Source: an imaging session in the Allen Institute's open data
# When the mouse stops and the pictures go on: a change of inhibitory regime in visual cortex

When this mouse stopped running in front of flashing pictures, most of the inhibitory neurons recorded in its primary visual cortex quietened within about three seconds. A tight group of 26 did the opposite, and slowly. On average they waited about four seconds, then climbed together for ten seconds or more. All lay within about 150 µm of the surface. Stopping in front of a plain grey screen roused them only a little. Their large, sustained surges came when the mouse stood still while pictures flashed.

The wider inhibitory population, especially its deeper cells, also depended on both pictures and state. Flashing pictures raised its average activity when the mouse ran, and pushed it below its grey-screen level when the mouse stood. That reversal helps to explain another signal, the rise in activity when an expected picture fails to appear.

## The circuit and the experiment

Cortical inhibitory neurons divide their work. As known from other studies, parvalbumin cells inhibit the cell bodies of excitatory neurons, and somatostatin cells inhibit their dendrites. VIP cells mainly inhibit other inhibitory cells, and neurogliaform cells spread slow inhibition through the upper layers. All combine sensory input with signals about the animal's state.

In this six-month-old male, inhibitory neurons of every class were targeted with the calcium indicator jGCaMP8s, so the class of any one cell is unknown. Two-photon imaging followed 545 cell bodies about 11 times a second, in eight planes of a column 400 µm wide. Eight cells that appeared in two planes are counted once. The 279 "upper" cells lay 28–146 µm deep, in layer 1 and upper layer 2/3. The 266 "deep" cells lay at 190–308 µm, roughly the lower part of layer 2/3. Activity is given as ΔF/F, the fractional rise of fluorescence above baseline.

For an hour, one of eight natural pictures flashed for 250 ms every 750 ms. The picture changed 358 times, and 204 flashes were omitted. Five minutes of grey screen came before and after, followed by ten showings of a 30-second film. The session comes late in a training protocol in which licking after a change earns water, and by its place in that protocol it uses a second picture set that the mouse had already met.

Only one lick was registered all hour, and no reward was earned beyond five free drops at the start. Whether the mouse was uninterested or the lick sensor failed, this was in effect unrewarded viewing. The mouse alternated between sustained fast running (44% of the hour, typically 61 cm/s) and settled stillness (33%), which let the same cells be seen many times in both states.

## A shallow ensemble builds up during pauses

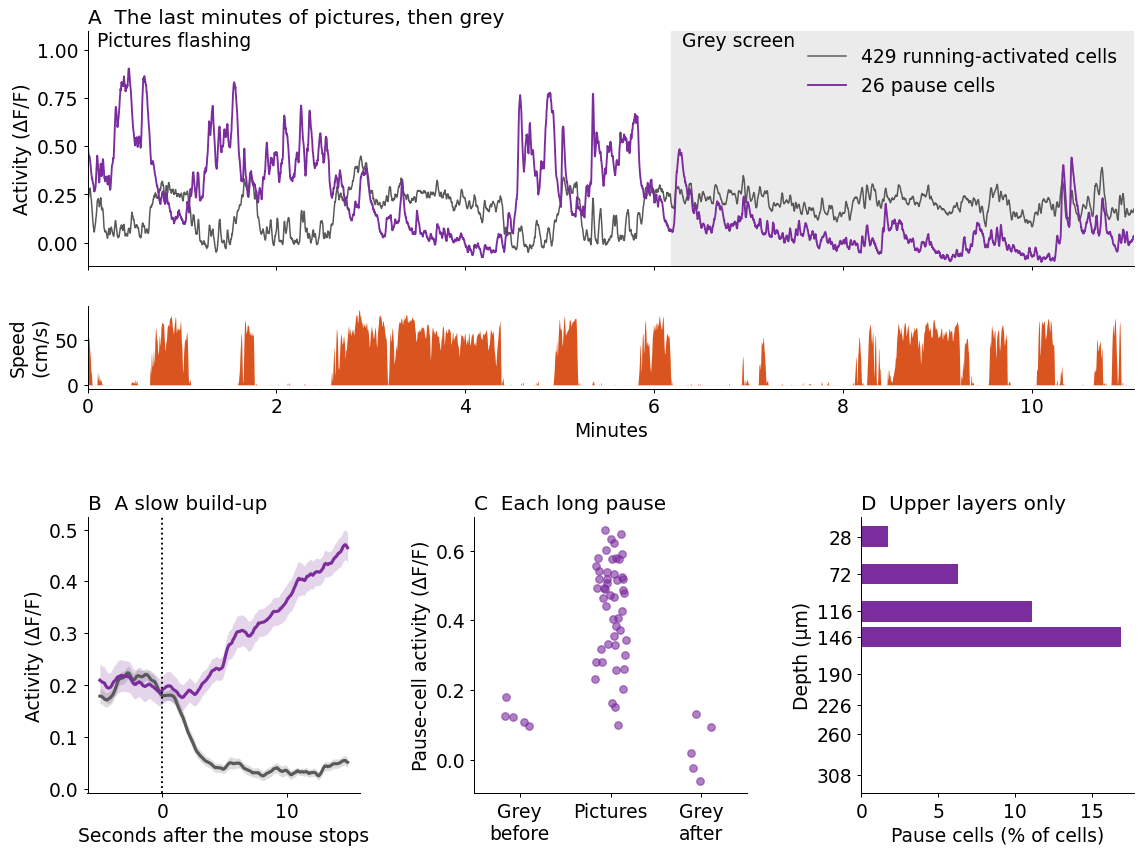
During the pictures, running raised the activity of 429 cells (79%) and lowered that of 65 (12%). Among the latter, 26 formed a tight ensemble, recognisable from their shared fluctuations without reference to behaviour. I call them pause cells. Pairs of them had a median correlation of 0.59, against 0.08 between a pause cell and other cells at similar depths. The correlation was still 0.54 for pairs over 250 µm apart, and it held within still periods alone. All 26 grouped together in each half of the hour, though with a looser fringe of 10 to 19 other cells.

Pause cells made up 11% of the cells at 116 µm and 17% at 146 µm. No deep cell was among the 26, but the boundary is soft. About two dozen other cells also rose slowly in pauses, and nine of these were deep, rising about a quarter as much as pause cells.

Across 39 stops lasting at least 15 seconds, the running-activated majority completed half of its fall in 1.9 seconds. On average, pause cells began to rise at about 4 seconds, and took 8 seconds to get halfway to their level at the end of that interval. They rose in 33 of the 39 stops, often in uneven steps, with the halfway point mostly falling anywhere from 2 to 10 seconds. They also subsided slowly, over the first ten seconds or more of the next run.

More than ten seconds into a pause they averaged 0.49 ΔF/F, four times their running level of 0.12. In such pauses on grey they averaged only 0.08, despite occasional brief surges, and every one of the 26 was lower. They still preferred rest on grey, where running took them down to about 0.02, so the pictures enlarged a preference that was already there. At rest they hardly followed individual flashes, yet the content mattered modestly: 20 of the 26 were most active during the same one of the eight pictures.

Movement of the brain is a poor explanation, since it would act at once, and as strongly on grey. Nor did the signal come from neuropil, the surrounding mesh of labelled fibres. Running dimmed the uncorrected fluorescence of all 26 cells while brightening the neuropil around each. (With the whole neuropil signal subtracted, the running-activated majority shrank to 60%.) One result does limit the name. During the film, pause cells were more active in running than in long pauses (0.31 against 0.20), so locomotion does not invariably suppress them.

Other work has found that most VIP cells prefer running, but that one superficial VIP type and some neurogliaform cells prefer rest. Rest-preferring types tend to express inhibitory receptors for acetylcholine (Bugeon and colleagues, Nature, 2022). My guess is that pause cells are one such type, receiving visual drive that is held in check during running. Their delay seems too long to be simple release from the neighbouring cells, whose fall is largely over before they start. It fits better with a neuromodulator fading after the run ends.

## Pictures push deep cells up in running and down at rest

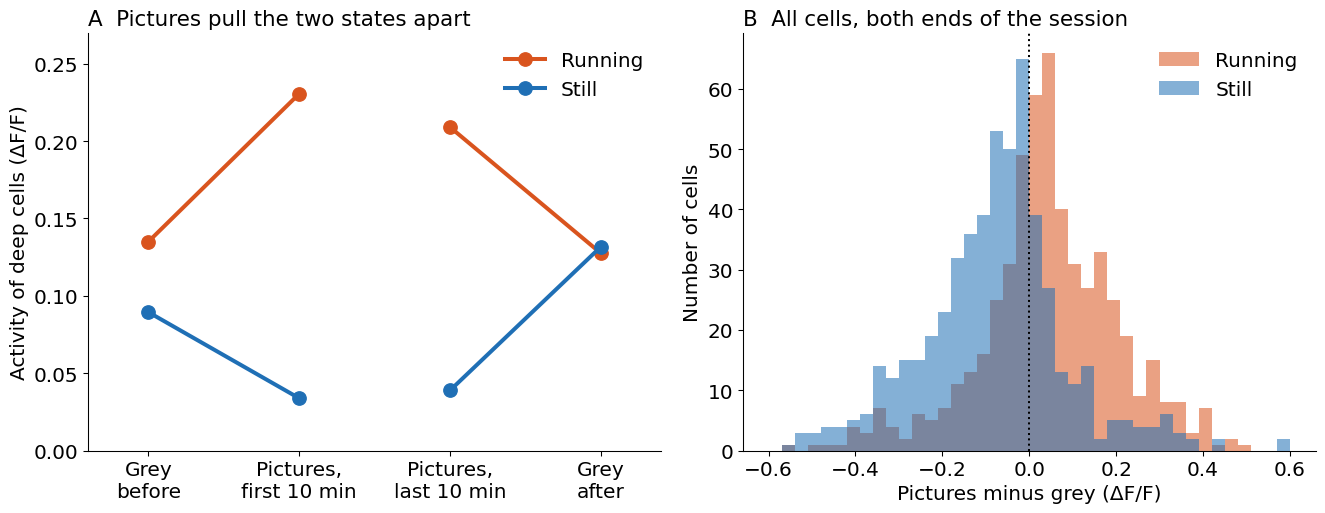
On grey, running made only a modest difference to the deep cells. They averaged 0.09 ΔF/F still and about 0.14 running before the pictures, and 0.13 in both states afterwards. The pictures pulled the two states apart, to 0.21–0.23 during running and 0.03–0.04 during settled stillness. The deep population's correlation with running speed was 0.72 during the pictures, but 0.42 and −0.07 in the two grey periods. Even the running effect in the first grey period was inflated by a drifting baseline.

Over all depths, about 72% of cells were less active under pictures than under grey when the mouse stood. When it ran, 67–71% were more active. These were not always the same cells: 41–44% did both, including about 56% of deep cells but only 30% of upper cells. During running, the pictures barely changed the upper cells' average.

The pattern appeared both when the pictures began and when they ended, so a steady drift cannot produce it. It weakened but survived when the whole neuropil signal was subtracted, with 63–65% of cells still lowered at rest and a quarter to a third reversing with state.

Running is known to affect inhibitory cells differently with and without visual stimulation (Pakan and colleagues, eLife, 2016). The notable feature here is that, at rest, a stream of pictures was a net suppressor of most inhibitory cells. One possible cause is that each flash is followed by a withdrawal of excitation in the local network, which outweighs the brief response. Excitatory cells were not recorded, so this is an inference. The resting mouse may also have been more alert on grey. The omissions, however, show that part of the suppression lifts within a second of a single missed flash.

## A missing picture moves cells towards their grey-screen level

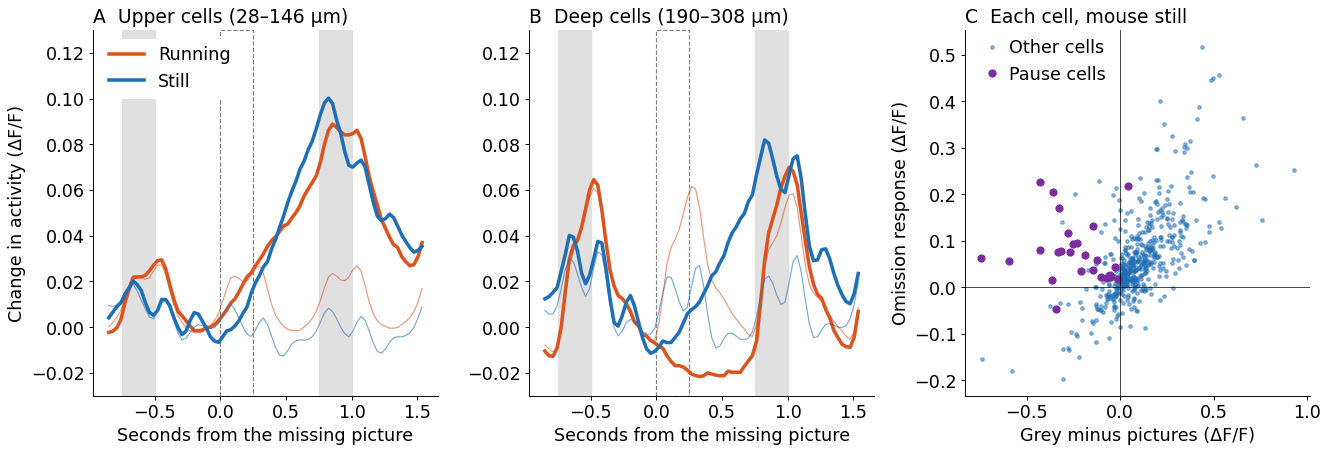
In the figure, thick lines show omissions and thin lines show ordinary flashes. Upper cells ramped upward through an omission in both states: 52% did so during running and 70% at rest. The ramp was most common at 72 µm, where it involved 66% and 81% of cells. VIP cells are known to ramp like this when a familiar picture is omitted (Garrett and colleagues, eLife, 2020), and they probably supply many of these cells.

The deep population reversed its response with state. Over 87 omissions during running, 109 deep cells fell below their usual course and 53 rose above it. Over 70 omissions at rest, 127 rose and only 29 fell. With the whole neuropil signal removed, the resting counts were 100 and 40. Omissions did not startle the mouse into running: it set off after 6% of them and after 8% of ordinary flashes.

One rule covers much of this. A cell that was more active on prolonged grey than under pictures tended to rise during an omission, and a cell that was less active tended to fall. Across cells the correlation was 0.62 for running and 0.58 for rest, although the two measures came from separate stretches of the recording. During running, the ramp also needed no missed event to start it. The ramping upper cells were already climbing at 0.14 ΔF/F per second before the picture was due, and carried on at 0.18–0.21. At rest they had no such head start, and began to climb only at about the time the picture was due.

Much of the omission signal is therefore probably recovery from the previous flash, allowed to continue, though the case is weaker at rest. Electrical recordings in this task likewise found that cortical firing ramps straight through the moment of omission (Nitzan and Buzsáki, Science Advances, 2025). The rule leaves more than half of the variation between cells unexplained, and pause cells break it. Prolonged grey quietened them, yet 22 of the 26 rose during omissions at rest. For them a brief gap in the pictures is different from their absence.

## Each flash evokes a sequence in running and two beats at rest

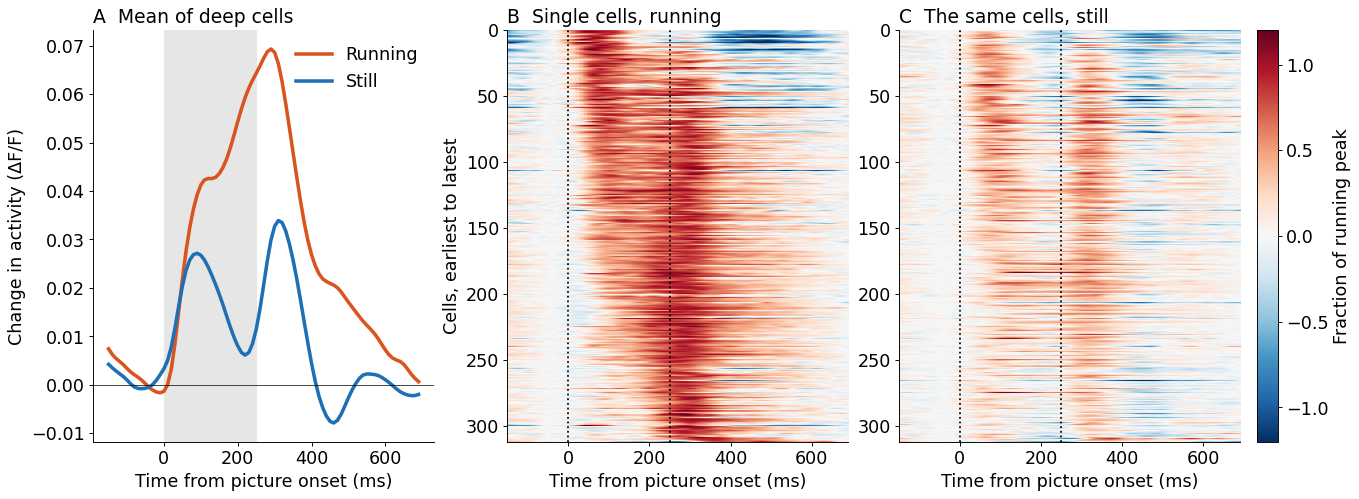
Activity began to rise within about 50 ms of picture onset in every plane, although absolute times are uncertain by 20–30 ms. For the first few tens of milliseconds, deep cells behaved much alike in the two states. During running they then kept climbing, to a peak of 0.069 ΔF/F at 290 ms. At rest they reached only 0.027 at 90 ms, and fell almost to baseline by 220 ms with the picture still on the screen. They peaked again, slightly higher, at 310 ms, undershot at 460 ms and made a small third rise near 550 ms. Between 90 and 200 ms, 86% of deep cells were declining at rest, against 32% during running. The neuropil had the same waveform, so the pattern belongs to the local inhibitory network broadly.

During running, cells joined the response in a repeatable order. Among 312 cells with a consistent response, the median time to half of the peak was 90 ms, and the central 80% spanned about 30 to 210 ms. The order was preserved between early and late trials (rank correlation 0.84, or about 0.7 with less consistent cells included), with a typical cell shifting by 20 ms. The figure sorts cells by their early running trials and shows their late ones. The order did not follow depth, and the very earliest cells included those already ramping before the flash. At rest, cells largely shared the same two beats, though the earliest favoured the first and the latest the second.

The similar onset suggests that input reaches the cortex in both states, and that running chiefly sustains what follows. The second resting beat is at least partly a response to the picture disappearing. Some flashes happened to last 233 or 267 ms instead of 250. Compared with the short ones, the long ones delayed the second peak by about 20 ms and the following dip by about 50 ms, while the initial rise barely moved. The running peak shifted by the full difference in duration.

The third rise came with no change on the screen, about 240 ms after the second. That spacing matches the 3–5 Hz rhythm which visual stimuli can evoke in mouse visual cortex, and which reduces the responsiveness of its neurons (Einstein and colleagues, Journal of Neuroscience, 2017). My guess is that the picture's arrival and departure each set off such a rhythm briefly, contributing to the net suppression at rest.

## Picture preferences withstand time better than a change of state

Inhibitory activity depended on which picture was showing in 88% of cells during running and 70% at rest. From the population's activity during one flash, the picture could be identified on held-out trials 99.9% of the time in running and 97% at rest, where chance is 12.5%. The suppressed resting circuit thus kept the picture's identity. Much of it lay in a standing pattern that outlasted each flash, partly through the slowness of calcium signals. The flash-locked increment alone gave 79% in running and 43% at rest.

Preferences barely moved over the hour. During running, a selective cell's profile across the eight pictures had a median correlation of 0.80 between the first and second halves, close to the 0.83 between random halves. The patterns of the first 20 minutes identified 99% of flashes in the last 20. Meanwhile the mean flash response shrank by 44% from the first ten minutes to the last, through habituation, a drift in focus of about 10 µm, or both.

Stopping changed preferences more than time did. Profiles correlated at 0.55 across states, against 0.84 within running and 0.74 within rest. The running patterns identified only 77% of resting flashes, though this rose to about 90% once each cell's overall change in level was allowed for.

Inhibitory cells are thought to pool input from nearby excitatory cells, so these stable preferences probably reflect which picture features fall on this patch of the visual map. Consistent with that, the neuropil alone identified 94% of running flashes. The change with state could reflect a different mix of inputs, or merely a different eye position.

## New input still registers without reward

A changed picture evoked a larger response than the same picture repeated. During running, 216 cells (40%) showed this enhancement, and the mean response grew by 0.025 ΔF/F from 0.034. At rest only 47 cells (9%) did, a gap that the number of trials does not explain. In proportion, however, the enhancement was no weaker at rest, where it roughly doubled a very small response. The running mouse also reacted, slowing by 10 cm/s after a change against 4 cm/s after a repeat. Relief from adaptation in the inputs to these cells would be enough to explain the enhancement.

The start of the film showed that stillness need not mean suppression. For the first 15 seconds the mouse stood almost motionless, yet upper cells averaged 0.38 ΔF/F, up from about 0.25 on the preceding grey. In four later motionless viewings of the same footage they averaged 0.00 to 0.11. Of all cells, 81% were more active on the first viewing than on any of those four. This was a single event after five minutes of blank screen, so unadapted visual input explains it as readily as a burst of arousal.

## The same partnerships persist on a blank screen

Cells that fluctuated together on grey also did so during the pictures. With running and the population-wide signal discounted, the pattern of pairwise correlations in each grey period matched that during the pictures at 0.47–0.51. The two grey periods, an hour apart, matched each other only slightly better, at 0.54. These figures exclude close neighbours, which might share stray light. Even the pause cells, much quieter on grey, stayed coupled there, correlating at about 0.38 with each other and 0.14 with other cells at similar depths.

Liking the same pictures was only a weak guide to spontaneous partnership, with a correlation of 0.12 against about zero for shuffled cells. Eight pictures sample visual preference only coarsely, but the groups may be defined more by cell type and shared modulatory input. Electrical coupling within inhibitory classes, known from other work, could contribute.

## What remains open

These results describe one column in one mouse that earned no rewards in its task. Upper and deep planes were imaged through separate channels, which may sharpen the contrast between them. The grey-screen comparisons rest on ten minutes that held only ten long pauses, and no pupil measurement was available to separate arousal from movement. The cell types and transmitters proposed above are hypotheses. The most useful next fact would be the molecular identity of the pause cells. If they are VIP cells, their rise might help to suppress the other inhibitory cells late in a pause. If they are neurogliaform cells, they might instead blanket the upper layers with slow inhibition while the animal stands before a repetitive scene.

